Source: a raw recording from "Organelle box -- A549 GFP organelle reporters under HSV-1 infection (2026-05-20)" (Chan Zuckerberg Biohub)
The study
Live A549 human lung adenocarcinoma cells, each well carrying one of eight GFP-tagged organelle markers, are left uninfected or infected with mCherry-tagged herpes simplex virus 1 (HSV-1) at MOI 3 and filmed on a spinning-disk confocal, to build a collection of organelle images during infection.

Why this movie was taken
It is one of 16 fields of infected well B4 with the VPS35 marker; 9 fields of well A4 are the uninfected control. It was not chosen for what it shows and may be uneventful. Top left: GFP-VPS35 (retromer / endosomes), a maximum projection that may not span the whole cell depth. Top right: label-free phase, one plane. Bottom left: the virus's mCherry, which fills infected cells, one plane. Bottom right: Hoechst (DNA), one plane. Eight frames, at 0, 3, 6, 9, 12, 15, 18 and 21 h after virus was added; 0.349 µm per pixel. Cells can move, divide or detach unseen between frames. Contrast is fixed, with gamma 0.7, and the brightest parts can saturate. Bleaching, drift and focus are not corrected. Fields of one well may overlap and are not independent replicates.

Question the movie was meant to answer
Do the VPS35 signal, cell shape, nuclei and viral mCherry change over 21 h after virus is added, and if so, when and in which cells?

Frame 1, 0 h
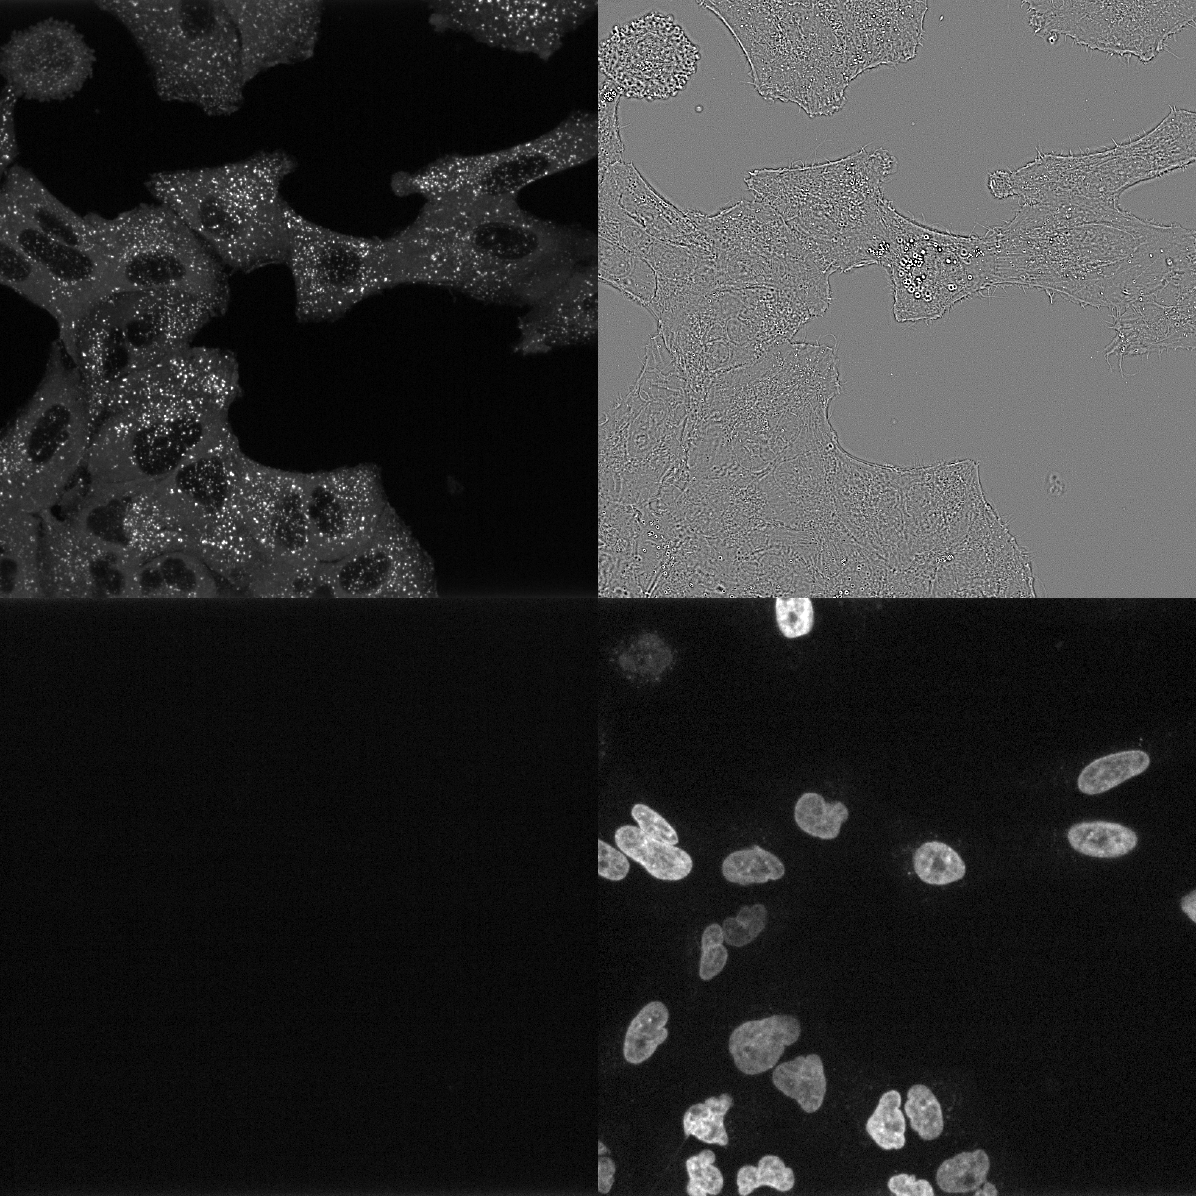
These A549 lung carcinoma cells sort membrane proteins through endosomes, and VPS35 is the core subunit of the retromer that does it. Retromer cycles between the cytosol and endosomes, where it gathers cargo into tubules bound for the Golgi or plasma membrane and so spares it from lysosomal breakdown. HSV-1 enters by fusing at the surface or after endocytosis, sends its capsid to a nuclear pore, replicates its DNA in the nucleus, and later acquires its envelope from trans-Golgi or endosome-derived membranes. The experiment therefore asks whether infection rearranges this sorting network, and in which cells.

At virus addition the cells look like a baseline. VPS35 sits on many separate puncta scattered through the cytoplasm over a diffuse cytosolic pool; puncta over the dark nuclei probably lie above or below them in the projection. The cells are spread in loose, connected islands with open edges. Most nuclei have textured chromatin and dark patches that are probably nucleoli, and several are lobed, so odd nuclear shape alone cannot later be credited to virus. One rounded cell with faint DNA signal and another packed with refractile vesicles or droplets also predate any viral effect. No cell shows mCherry, as expected before viral gene expression; this does not reveal which cells have bound virus.

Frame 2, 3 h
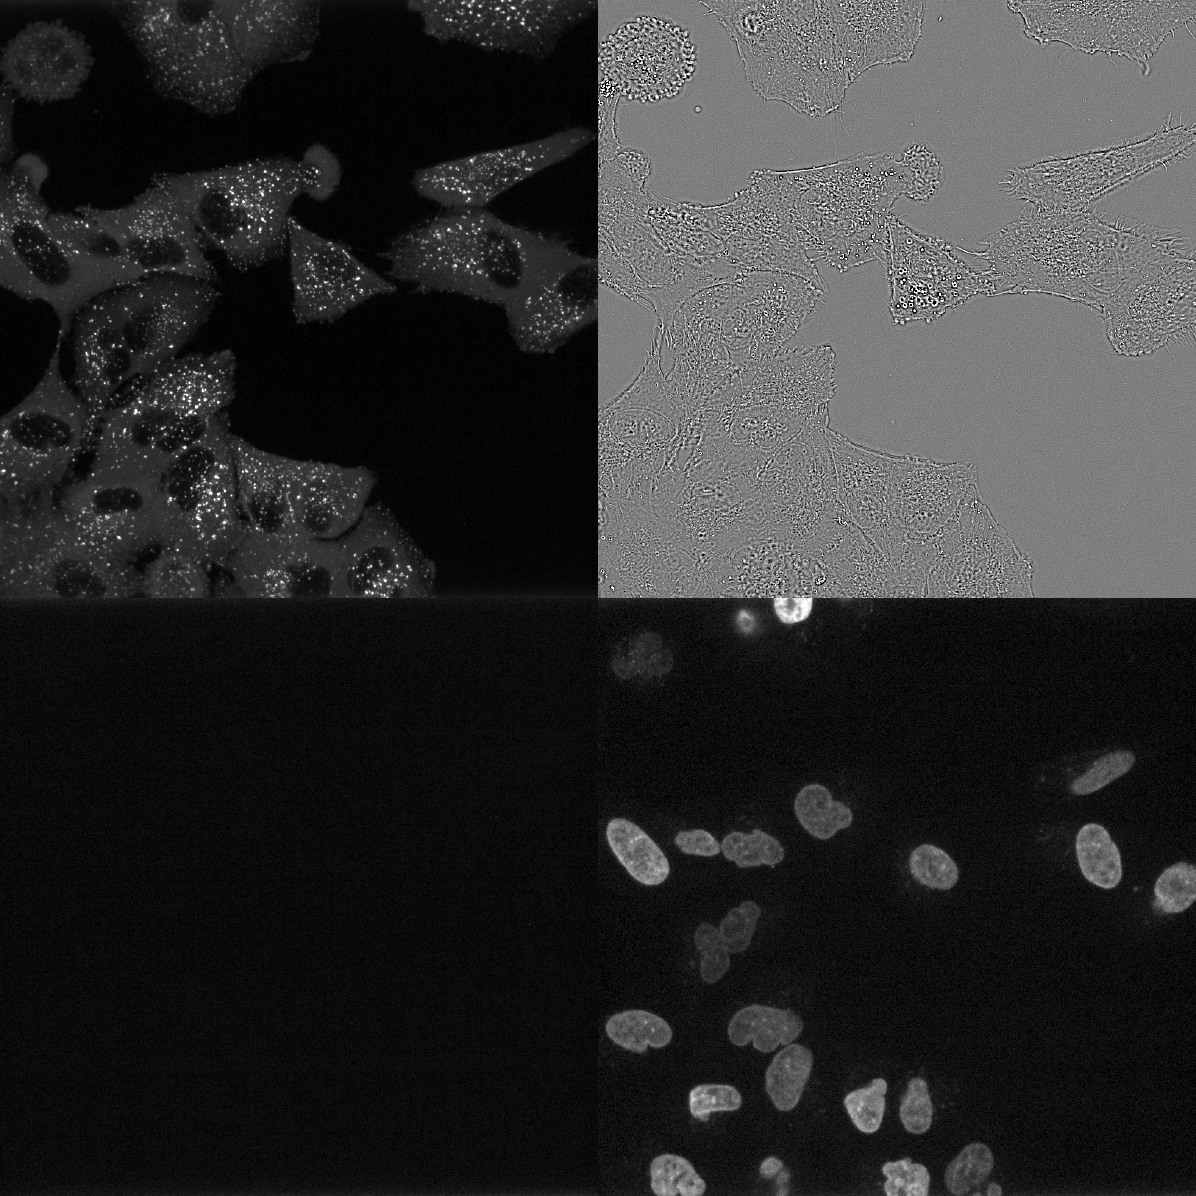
By 3 h the cells have rearranged their VPS35-bearing endosomes, but infection has not yet declared itself: no cell shows mCherry above background. In other HSV-1 infections, immediate-early genes are usually active by now, so silence does not mean uninfected.

VPS35 puncta, spread through most of the cytoplasm at 0 h, now gather to one side of the nucleus in several cells, leaving margins with mostly diffuse signal; cytoplasm more than 3 µm from any punctum rises from about 9 to 15%. Dynein probably draws endosomes inward along microtubules. Three uninfected fields show no such rise and another infected field does, which favours an early response to virus over handling; a third infected field does not, so the response is not general.

The droplet-filled cell has drawn into a triangle, and the elongated cell has parted from its neighbour, while puncta-poor, rounded lobes bulge from two cells. Several nuclei look smoother and dimmer; uninfected nuclei also dim over these hours, though less, so bleaching or focus explains at least part. A small DNA body beside the brightest nucleus coincides with a round vacuole, perhaps an engulfed fragment.

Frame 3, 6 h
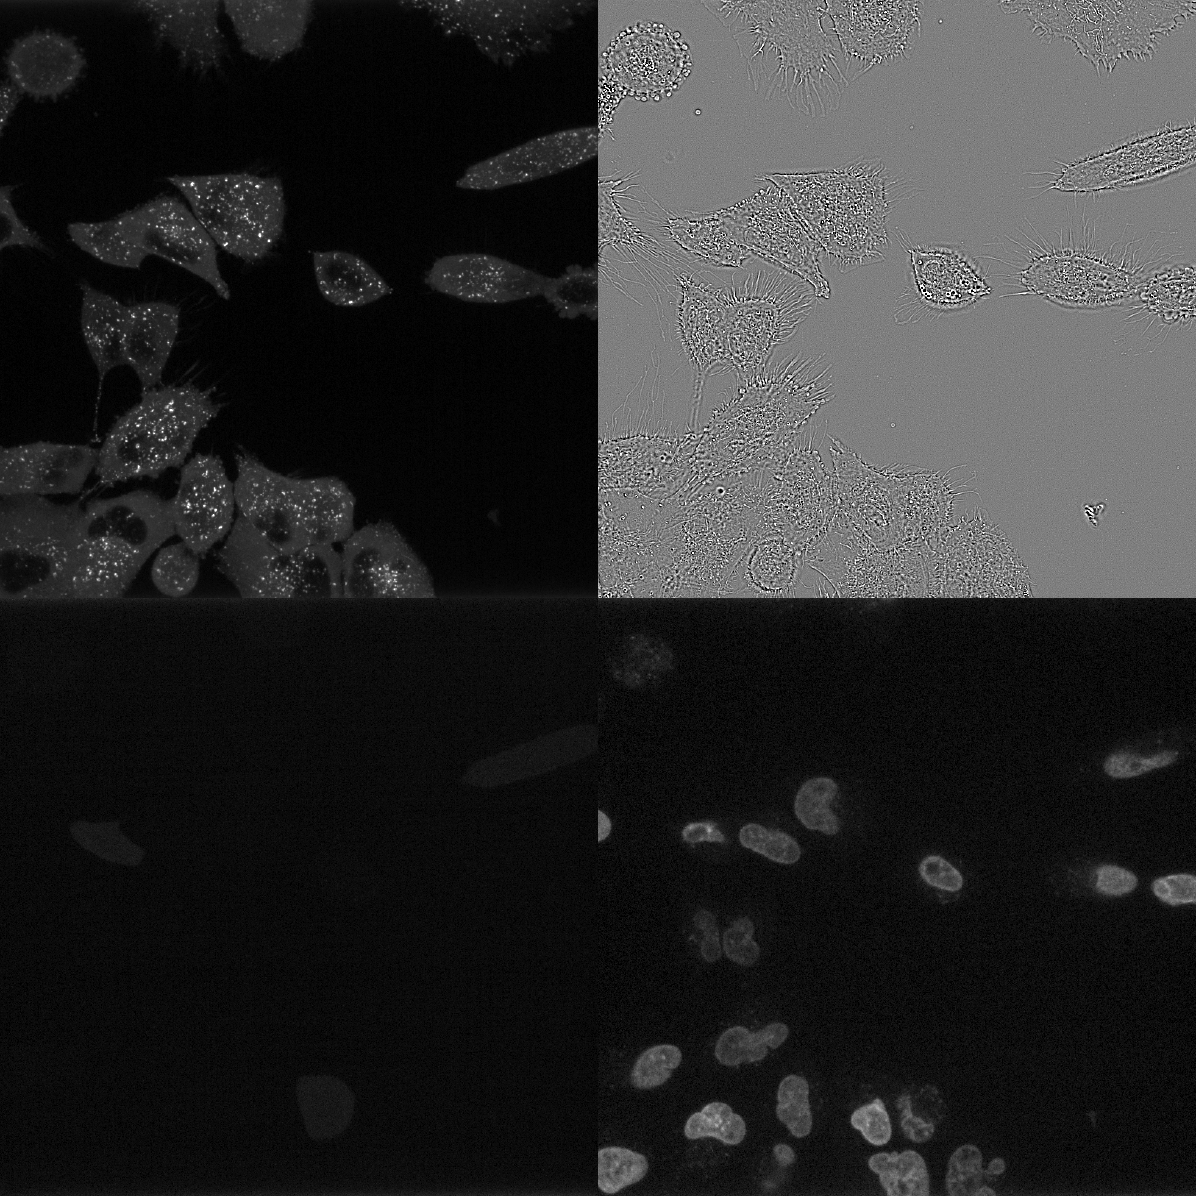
Infection now declares itself: viral genes are being expressed strongly enough for faint mCherry to fill three cells, namely the elongated cell, the left partner of an adjoining pair, and one cell in the lower island. In the last two, Hoechst is now uneven, leaving a hollow in one nucleus and a dim, broken outline in the other. Expanding viral replication compartments probably push host chromatin aside, as in other HSV-1 infections [PMC6832731], although one plane cannot exclude folding or focus. The droplet-filled cell has a similar dark nuclear area and a bare trace of mCherry, as do a rounded cell and one at the top, so infection is probably wider than the three bright cells.

Cell retraction is much broader than mCherry. Islands have broken apart, and many cells have narrowed, trailing thin processes that are probably retraction fibres left at old adhesions; cells cover about 33% of the field, down from 53% at 0 h. Uninfected fields spread over the same hours while two other infected fields shrink alike, so early infection is the likelier cause, although a difference between the two wells is not excluded. VPS35 puncta persist but look sparser and finer in the elongated cell and the left partner; the lower mCherry-positive cell keeps many, so retromer loss is not uniform.

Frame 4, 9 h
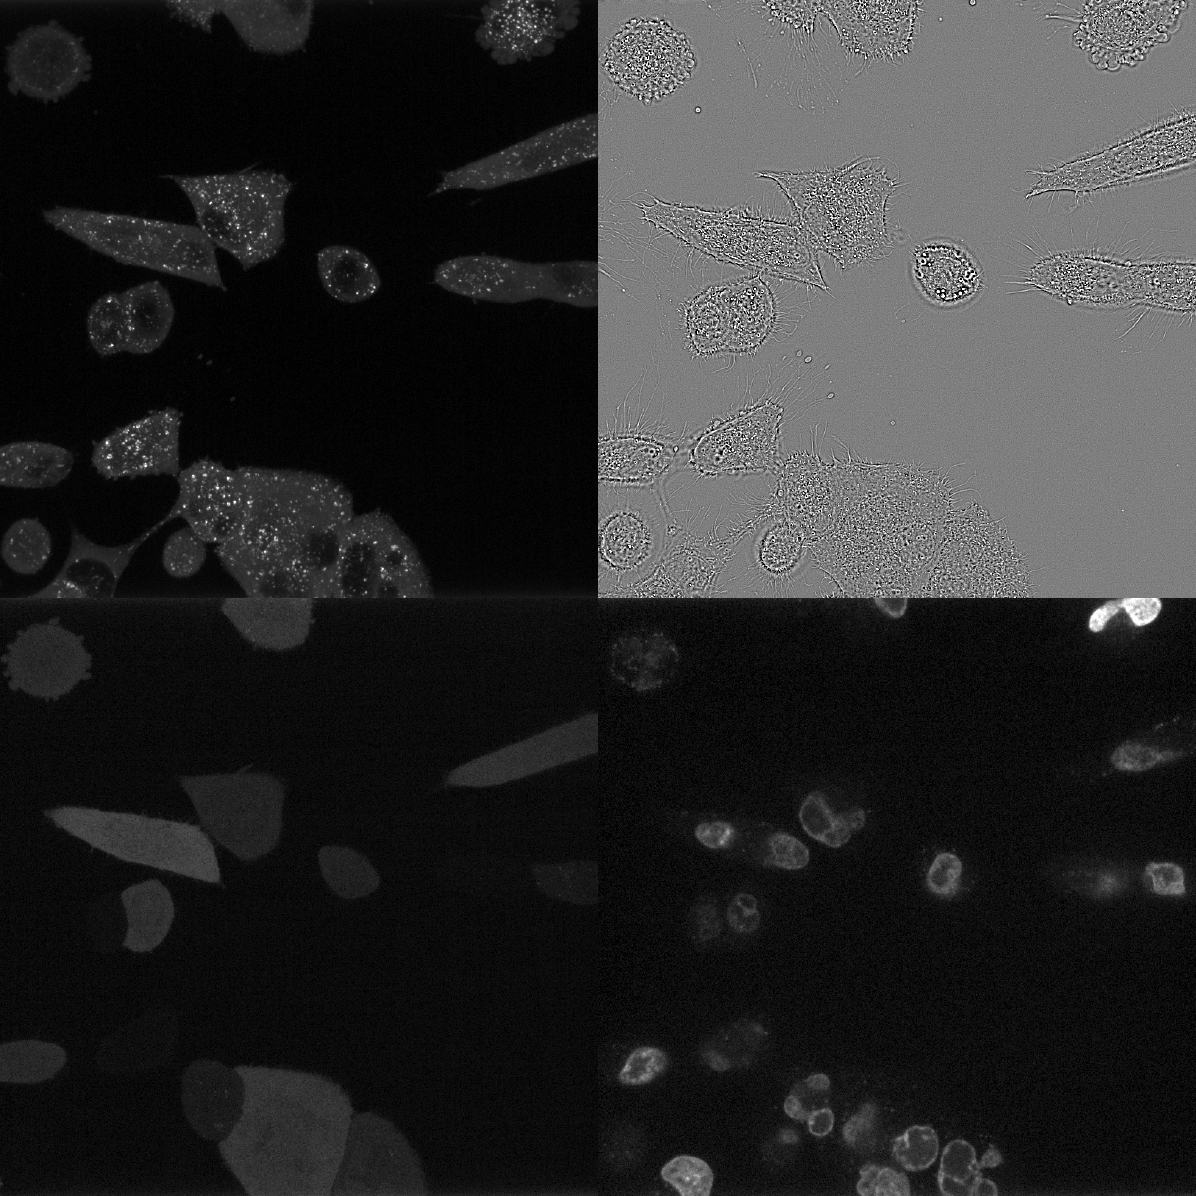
Infected cells have probably begun to fuse. At 6 h viral mCherry stopped at the boundary between the left partner and its neighbour; now both nuclei share one spindle with even mCherry and no VPS35 boundary. The middle cells of the lower island have likewise merged into a multinucleate sheet, while the cells flanking it on each side stay dimmer behind sharp mCherry steps. HSV-1 glycoproteins on infected surfaces can drive such fusion, though independent infection and overlap are not fully excluded. The steps show that contact alone is not enough.

Viral expression has spread to most cells, including the droplet-filled cell, supporting its suspected earlier infection. Many nuclei are now hollow, with Hoechst confined to rims and strands, strengthening the case for replication compartments displacing chromatin. One cell at the top has contracted and is blebbing heavily over very bright, lobed DNA, with no visible mCherry; its nucleus lay outside the field before, so condensation was not observed. It may be dying, detaching under stress, or infected but not yet expressing.

VPS35 puncta are scattered through the merged sheet, sparse in the spindle and abundant in its mCherry-positive neighbour, so endosomal retromer persists without one uniform response.

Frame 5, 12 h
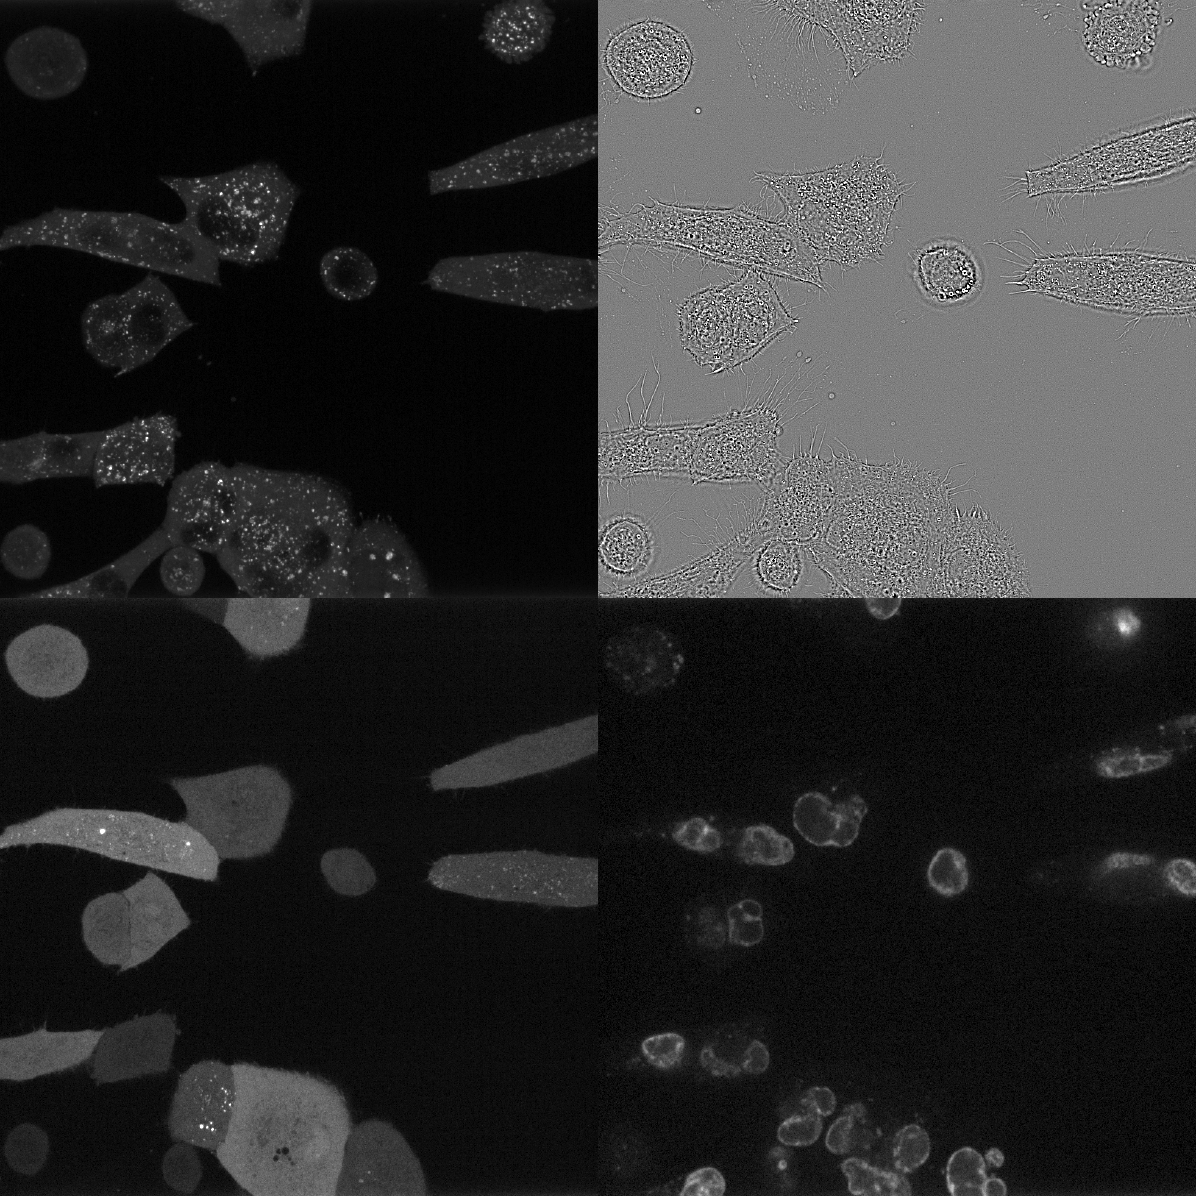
Viral gene expression is now reaching high levels: mCherry has brightened in almost every cell, and the dim half of the rounded pair now clearly expresses it. The lower spindle near the round droplet-filled cell probably arose by fusion. At 9 h it had a waist with mCherry on only one side; now two nuclei share even mCherry and no waist, although late expression in the second cell is possible. Sharp mCherry steps persist elsewhere, so membranes still separate many touching cells.

MCherry puncta, faint in two cells at 9 h, are now conspicuous in several. These are probably protein accumulating in lysosomes or autophagosomes; the VPS35-rich polygonal cell lacks them and they rarely coincide with VPS35 bodies, arguing against signal spillover and against retromer endosomes as their site.

More nuclei are smooth, swollen rings, consistent with expanding replication compartments. VPS35 puncta remain in most cells, but the spread, dimmer cell flanking the sheet's free edge now carries a few coarse bodies, suggesting endosome enlargement or clustering. The blebbing cell at the top, still without clear mCherry, has shrunk and rounded, while others have respread, including the spindle's neighbour, from about 810 to 960 µm²; retraction is not one-way.

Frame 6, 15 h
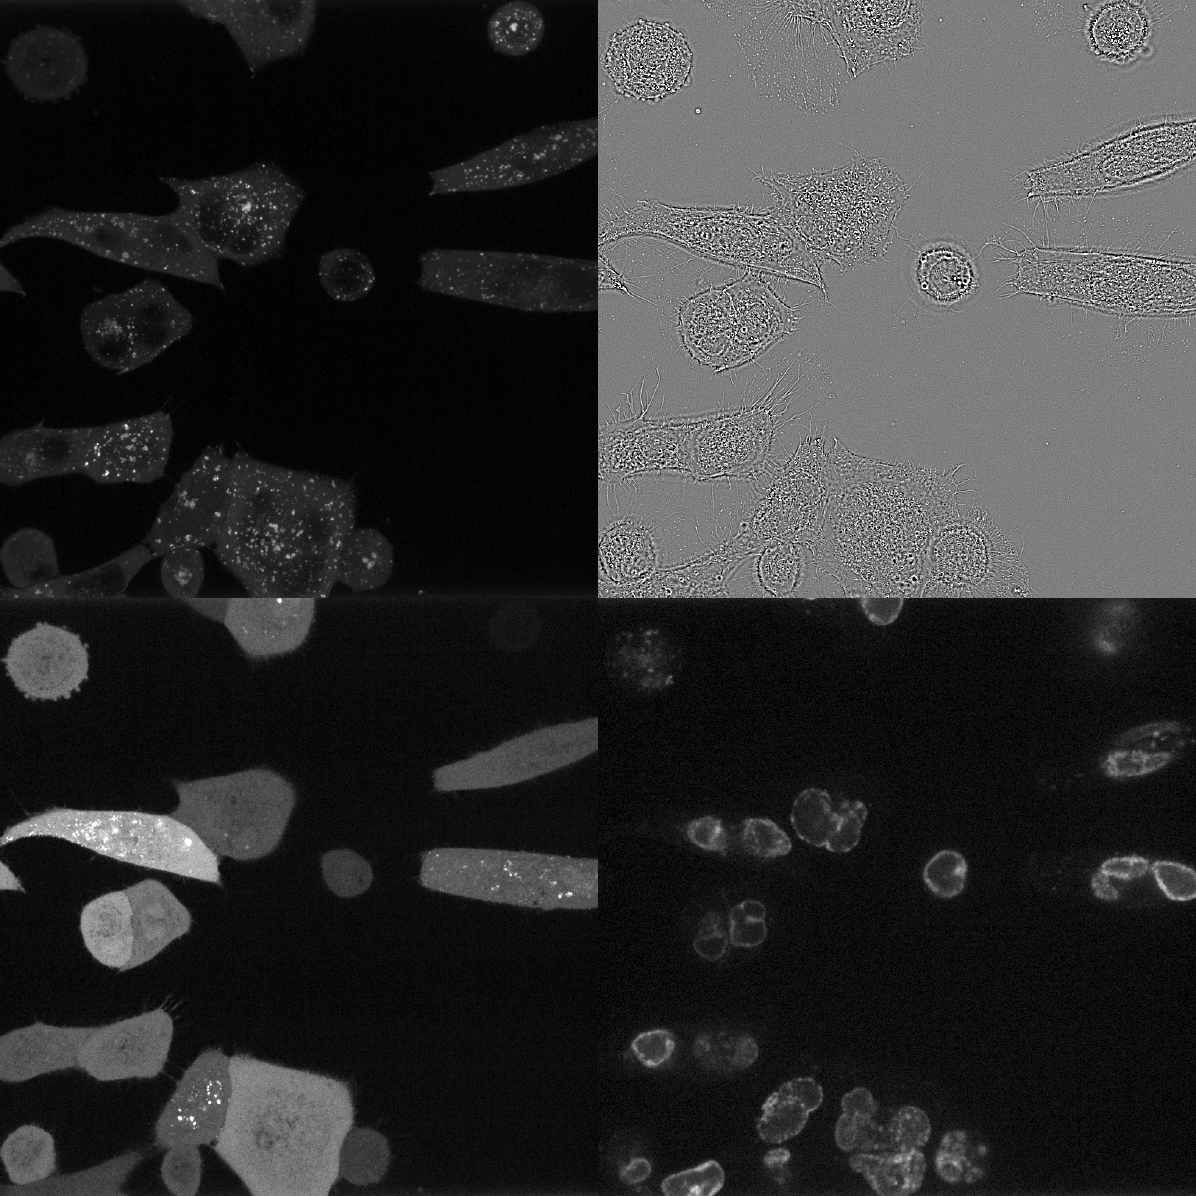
Viral gene expression is still rising, and each cell keeps its own timetable. In the rounded pair the formerly dim half has overtaken its partner, yet the mCherry step between them stays sharp, so this is the cell's own expression and not shared cytoplasm. The VPS35-rich polygonal cell has also caught up with its neighbour; a faint boundary remains and most puncta stay on its side, favouring late expression over full fusion.

The central spindle has brightened strongly and filled with mCherry puncta, consistent with increasing lysosomal or autophagic accumulation. VPS35 puncta persist, but those in the large sheet are coarser and more clustered, suggesting endosome enlargement or aggregation. The sheet's nuclei now crowd together, as in a syncytium.

The dim cell flanking the sheet, still spread at 12 h, has rounded up on its own, probably losing adhesion. The cell that was already round at 0 h, smooth-edged at 12 h, bears surface blebs again, as it did before any viral expression and at 9 h; its blebbing comes and goes and is not evidence of new viral damage. The shrunken cell at the top now shows very faint mCherry, so it is infected late or weakly and still makes protein.

